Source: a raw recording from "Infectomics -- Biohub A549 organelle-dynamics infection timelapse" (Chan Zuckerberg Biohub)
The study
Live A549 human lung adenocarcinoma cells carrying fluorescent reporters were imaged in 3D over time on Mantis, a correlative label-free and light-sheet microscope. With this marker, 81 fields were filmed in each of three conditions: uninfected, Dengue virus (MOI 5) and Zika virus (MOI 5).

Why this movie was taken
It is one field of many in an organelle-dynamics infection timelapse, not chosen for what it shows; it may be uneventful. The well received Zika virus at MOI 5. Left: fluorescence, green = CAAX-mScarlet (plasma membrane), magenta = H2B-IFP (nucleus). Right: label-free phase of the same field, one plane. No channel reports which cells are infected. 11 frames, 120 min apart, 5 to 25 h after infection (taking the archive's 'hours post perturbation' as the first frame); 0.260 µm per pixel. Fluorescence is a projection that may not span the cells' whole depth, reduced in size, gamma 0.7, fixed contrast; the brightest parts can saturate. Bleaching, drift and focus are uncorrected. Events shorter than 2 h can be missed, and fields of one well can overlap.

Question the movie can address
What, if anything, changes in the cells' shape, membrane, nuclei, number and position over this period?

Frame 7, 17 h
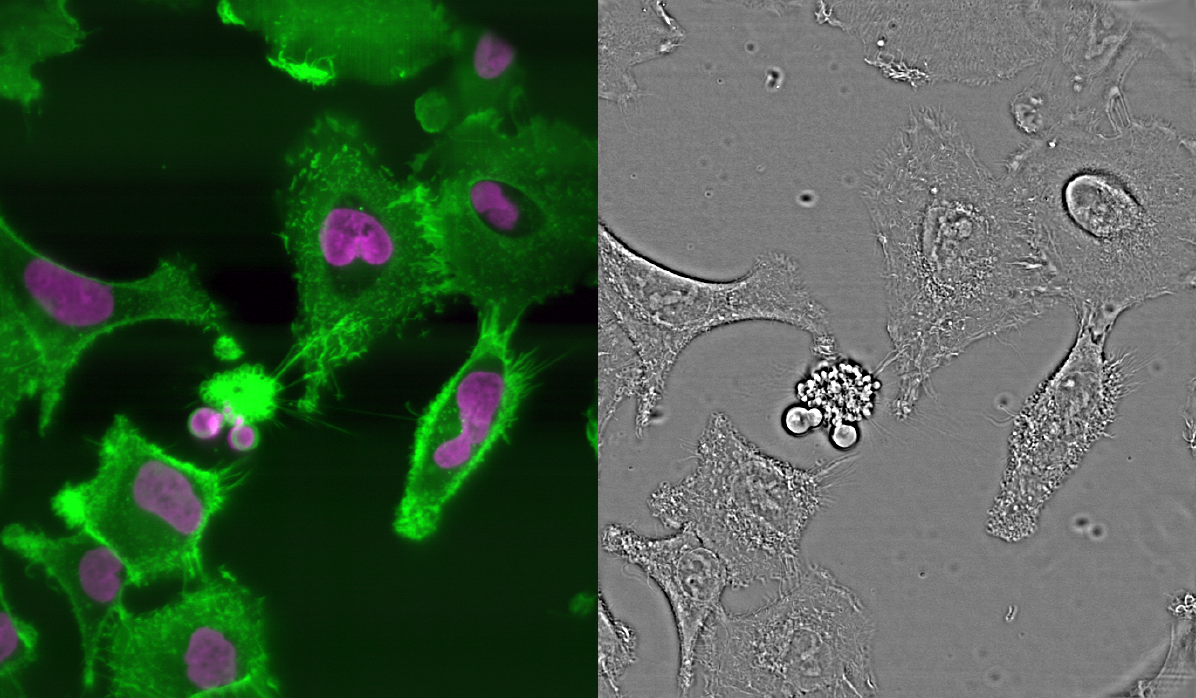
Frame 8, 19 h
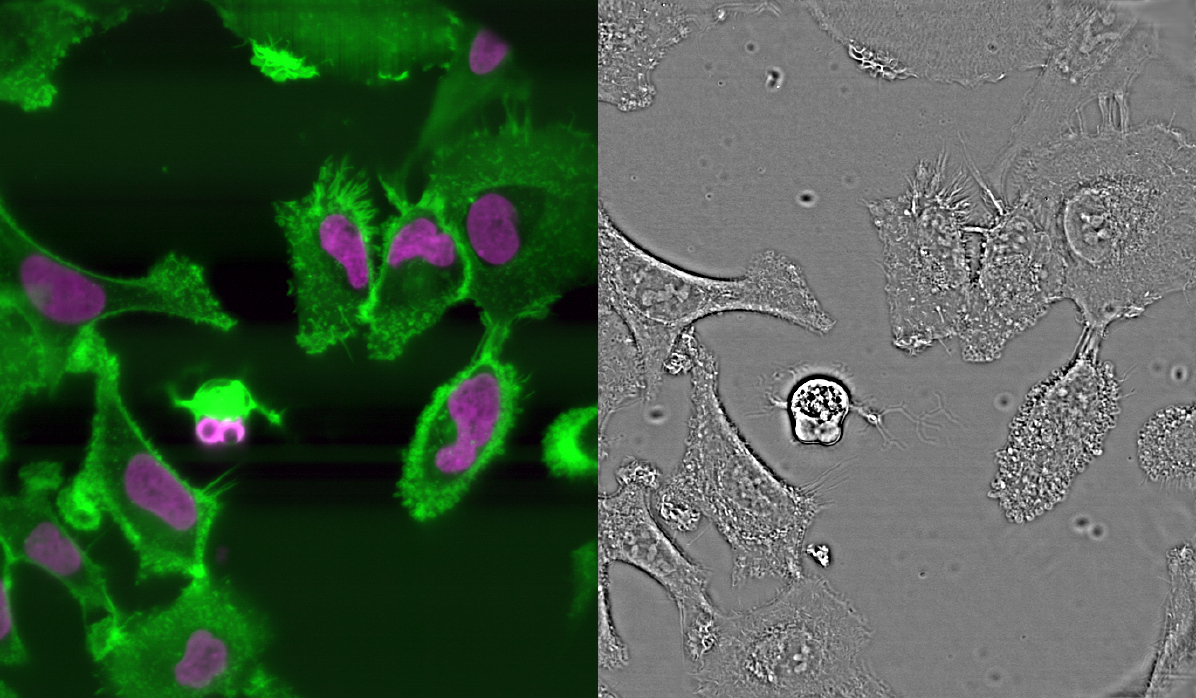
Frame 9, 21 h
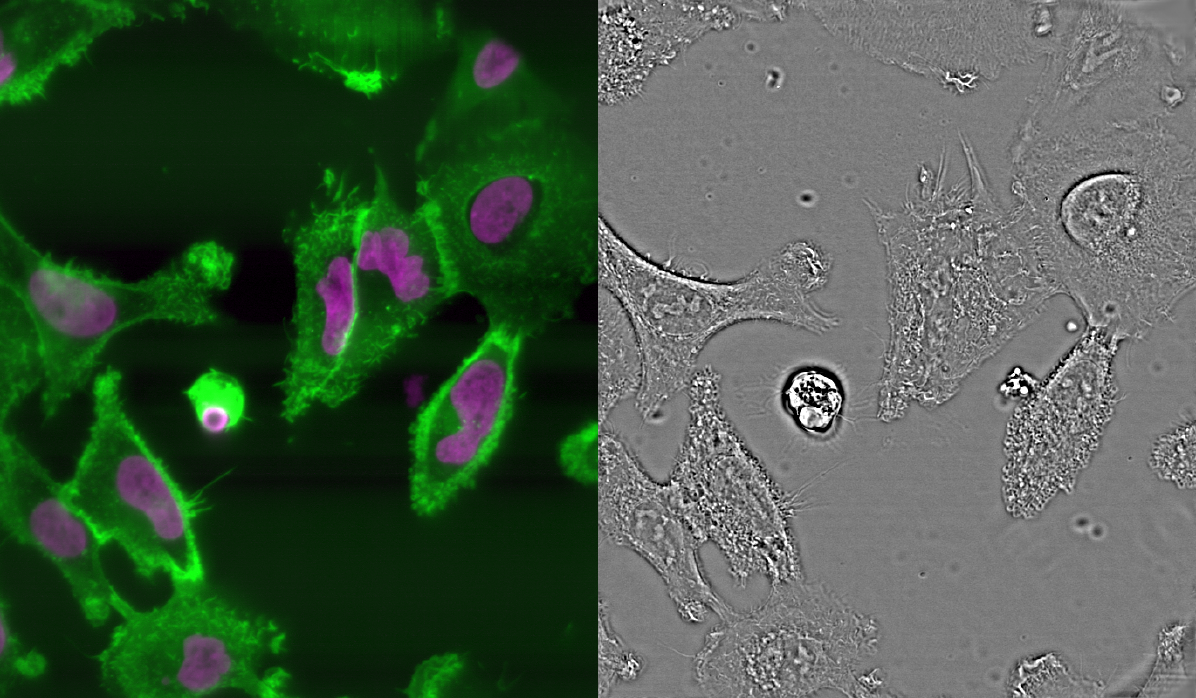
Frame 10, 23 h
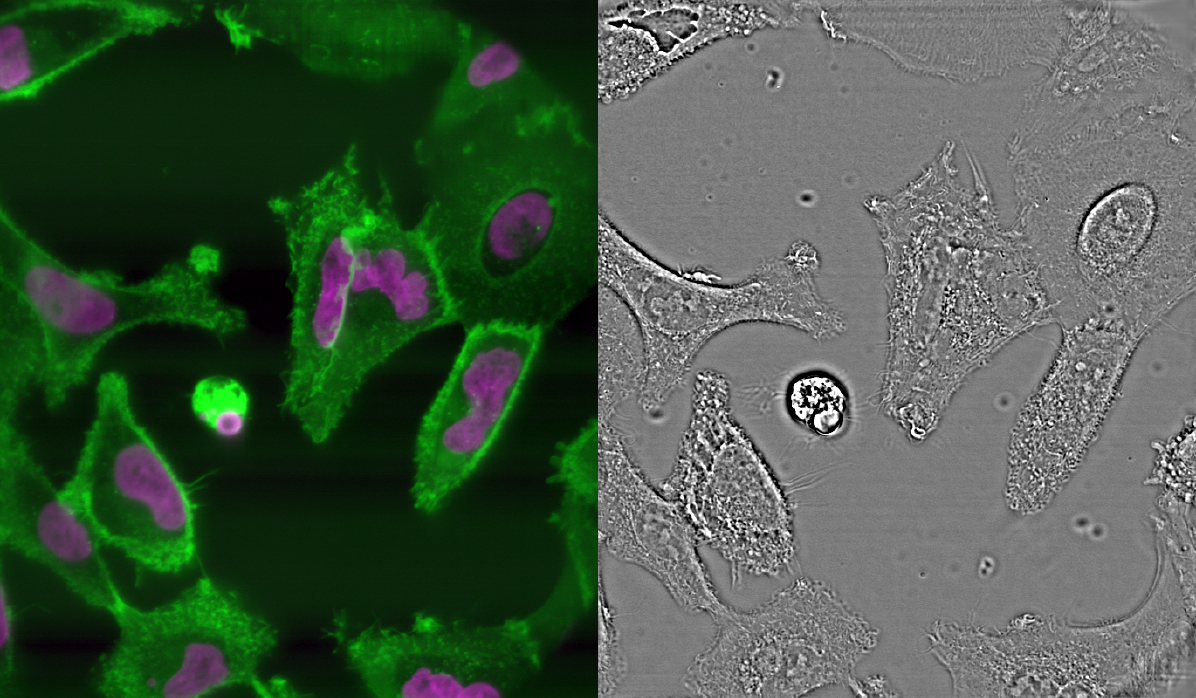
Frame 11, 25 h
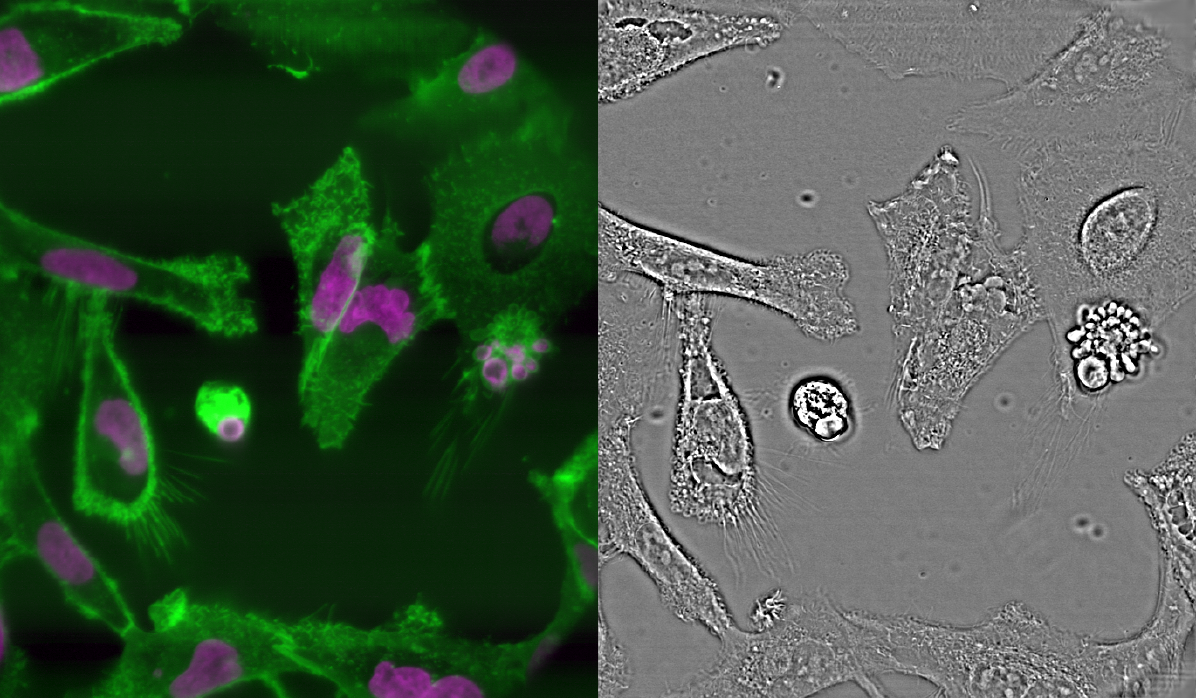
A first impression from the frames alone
Two probable sisters diverge in nuclear shape: one stays smooth and elongated, the other becomes a multilobed arch. Seen: at 19 h the two nuclei have similar area and H2B content. By 21 to 25 h the left one is a smooth elongated body along the shared border, while the right one is deeply lobed around a CAAX-poor, granule-packed zone. The mother's nucleus was already notched against such a zone at 15 to 17 h. Inference: if the zone is a perinuclear organelle mass, possibly virus-remodelled ER, one daughter may have inherited most of it, so division would distribute the deforming structure unequally. Missegregation, or simple compression by the sister, could also explain the lobing.

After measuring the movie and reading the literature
Sister nuclei of different shape after one division
In one apparent division in a Zika-exposed well, one daughter nucleus ended up long and smooth and its sister lobed; one of four uninfected sister pairs briefly showed a milder difference, and nothing here tests whether virus or unequal inheritance caused it.

Tests that the proposed cause needs cannot be run: no channel marks infection, ER or viral protein, and frames 2 h apart missed the division. The one indirect test, phase texture, came out against it.

What is seen concerns one pair. A flat cell in a Zika-exposed well has one nucleus at 17 h; at 19 h two cells with re-spreading edges and a cleft between them lie in its place. That they are sisters is inferred. Their nuclei match in area and H2B at 19 h. Solidity then goes 0.93, 0.90, 0.93, 0.95 on the left and 0.89, 0.88, 0.83, 0.85 on the right. The gap is clear in 2 of 4 frames, 23 and 25 h, where touching nuclei had to be split. At 21 h the left nucleus is notched too, and at 19 h the right one was already concave.

Projection could hide folds or tilt in the left nucleus and make it look smoother. It could not turn one convex nucleus into a lobed outline, so the right nucleus's lobing is real in projection; its three-dimensional form is unknown.

Unequal inheritance predicts more granular material around the lobed nucleus. Phase texture was equal or higher around the other nucleus in 4 of 4 frames, though the ring was not limited to each cell and shows one plane.

The uninfected comparison cuts both ways. In 1 of 4 pairs, a notched mother beside a CAAX-poor zone gave one elongated and one lobed daughter (0.930/0.877), relaxing to 0.965/0.931 two hours later. So the kind of asymmetry needs no virus. But 0 of 4 reached the 0.10 seen here, and only 2 were followed 4 h or more; their differences grew to about 0.03. This pair is thus more extreme and lasts longer than the few controls. Uninfected fields also contain one persistent multilobed nucleus and one chromatin bridge, so a mitotic error remains a serious rival.

Late low-solidity nuclei are more frequent in 2 of 3 Zika fields than in most uninfected frames, which goes against a purely ordinary reading; but the third Zika field is low, ranges overlap, touching nuclei were not separated, and each condition is one well.

The record reports none of this. The nearest paper opened, PMC5180086, shows Zika-linked mitotic abnormalities in neural progenitors with H2B. Left as new is a single A549 pair with growing shape difference. I judge it most likely ordinary post-mitotic reshaping (about 55%), with no wider claim about Zika-infected cells.

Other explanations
(1) Mitotic error or imperfect nuclear reassembly: about 25%. For: rounded lobes, and deepening instead of relaxing; uninfected movies hold one persistent multilobed nucleus with small bodies (f4-f9) and one chromatin bridge (f4-f9). Against: H2B ratio 0.98-1.12; no bridge or micronucleus seen. Untested: anaphase was not filmed.
(2) Zika-remodelled ER deforming the nucleus without unequal inheritance: about 13%. For: granular perinuclear zone; fraction of nuclei with solidity below 0.9 at f9-f11: main 0.25, 0.29, 0.29; B_4_002005 0.27, 0.11, 0.33. Against: B_4_008006 0, 0.05, 0.05; uninfected 0-0.19 at the same times and up to 0.22 at f1; touching nuclei unsplit; one well per condition. Untested: no infection or ER marker.
(3) Unequal inheritance of a deforming mass, viral or not: about 4%. Against: ring phase texture equal or higher around the left sister in 4 of 4 frames, a weak proxy (one phase plane; the ring was not confined to each cell and includes cell edges). Untested directly.
(4) Compression by the sister alone: about 3%. For: nuclei touch at f10-f11. Against: lobes on the right nucleus are seen at f9, before contact, and away from the border.
(5) Projection: could account for part of the left nucleus's smooth look (tilt or hidden folds). It cannot make one convex nucleus look lobed, since a projected convex body has a convex outline.

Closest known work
Nearest opened: PMC5180086, live H2B imaging of Zika-infected human neural progenitors with more abnormal mitoses (laggards, micronuclei, multipolar spindles) than mock. Same: virus, H2B, live divisions. Differs: neural cells, 10-min intervals, at least 500 mitoses per condition; no sister-to-sister nuclear shape in the passages read. What is left as new here: one A549 pair whose shape difference grows over 4 h, without proof of infection.
PMC10754076 (opened): Zika compartments converge beside the nucleus; passages read do not treat partition at division.
PMC10308086 (opened): states that nuclear shapes arise from cumulative deformations after mitosis; no virus or sister comparison in the passages read.
PMC13517270 (opened): NS3-driven perinuclear compartment; no match for mitosis or deformation words.
PMC10766649 (opened) and PMC8435300 (opened): flavivirus organelles; no lobed-nucleus passage found.
PMC9093132 and PMC13761373: abstracts only; Zika mitotic catastrophe in neural progenitors, and nuclear blebs typically forming within 12 h of mitotic exit.
One search found no account of unequal partition of flavivirus compartments between daughters.

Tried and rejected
Plain thresholding merged the sisters at f10-f11; a seeded split was used. Projected H2B rises from 1290 (mother, f7) to 1710 (sum, f8), so it is not a DNA measure; only same-frame sister ratios are used. CAAX in the concavity is confounded by the nucleus. Control pairs with merged masks (B_2_002000 f4 upper pair, B_4_002005 f4 one pair) were dropped. Three candidate pairs in B_2_005003 (f10 differences 0.014, 0.013, 0.041) were not counted because identities are uncertain. B_4_002005 f4 and f11 pairs (differences 0.002 and 0.013) were measured in one frame each, so they say nothing on later divergence. Tests that cannot be run here: viral, ER, lamin or tubulin label; anaphase at short intervals; 3D stacks.

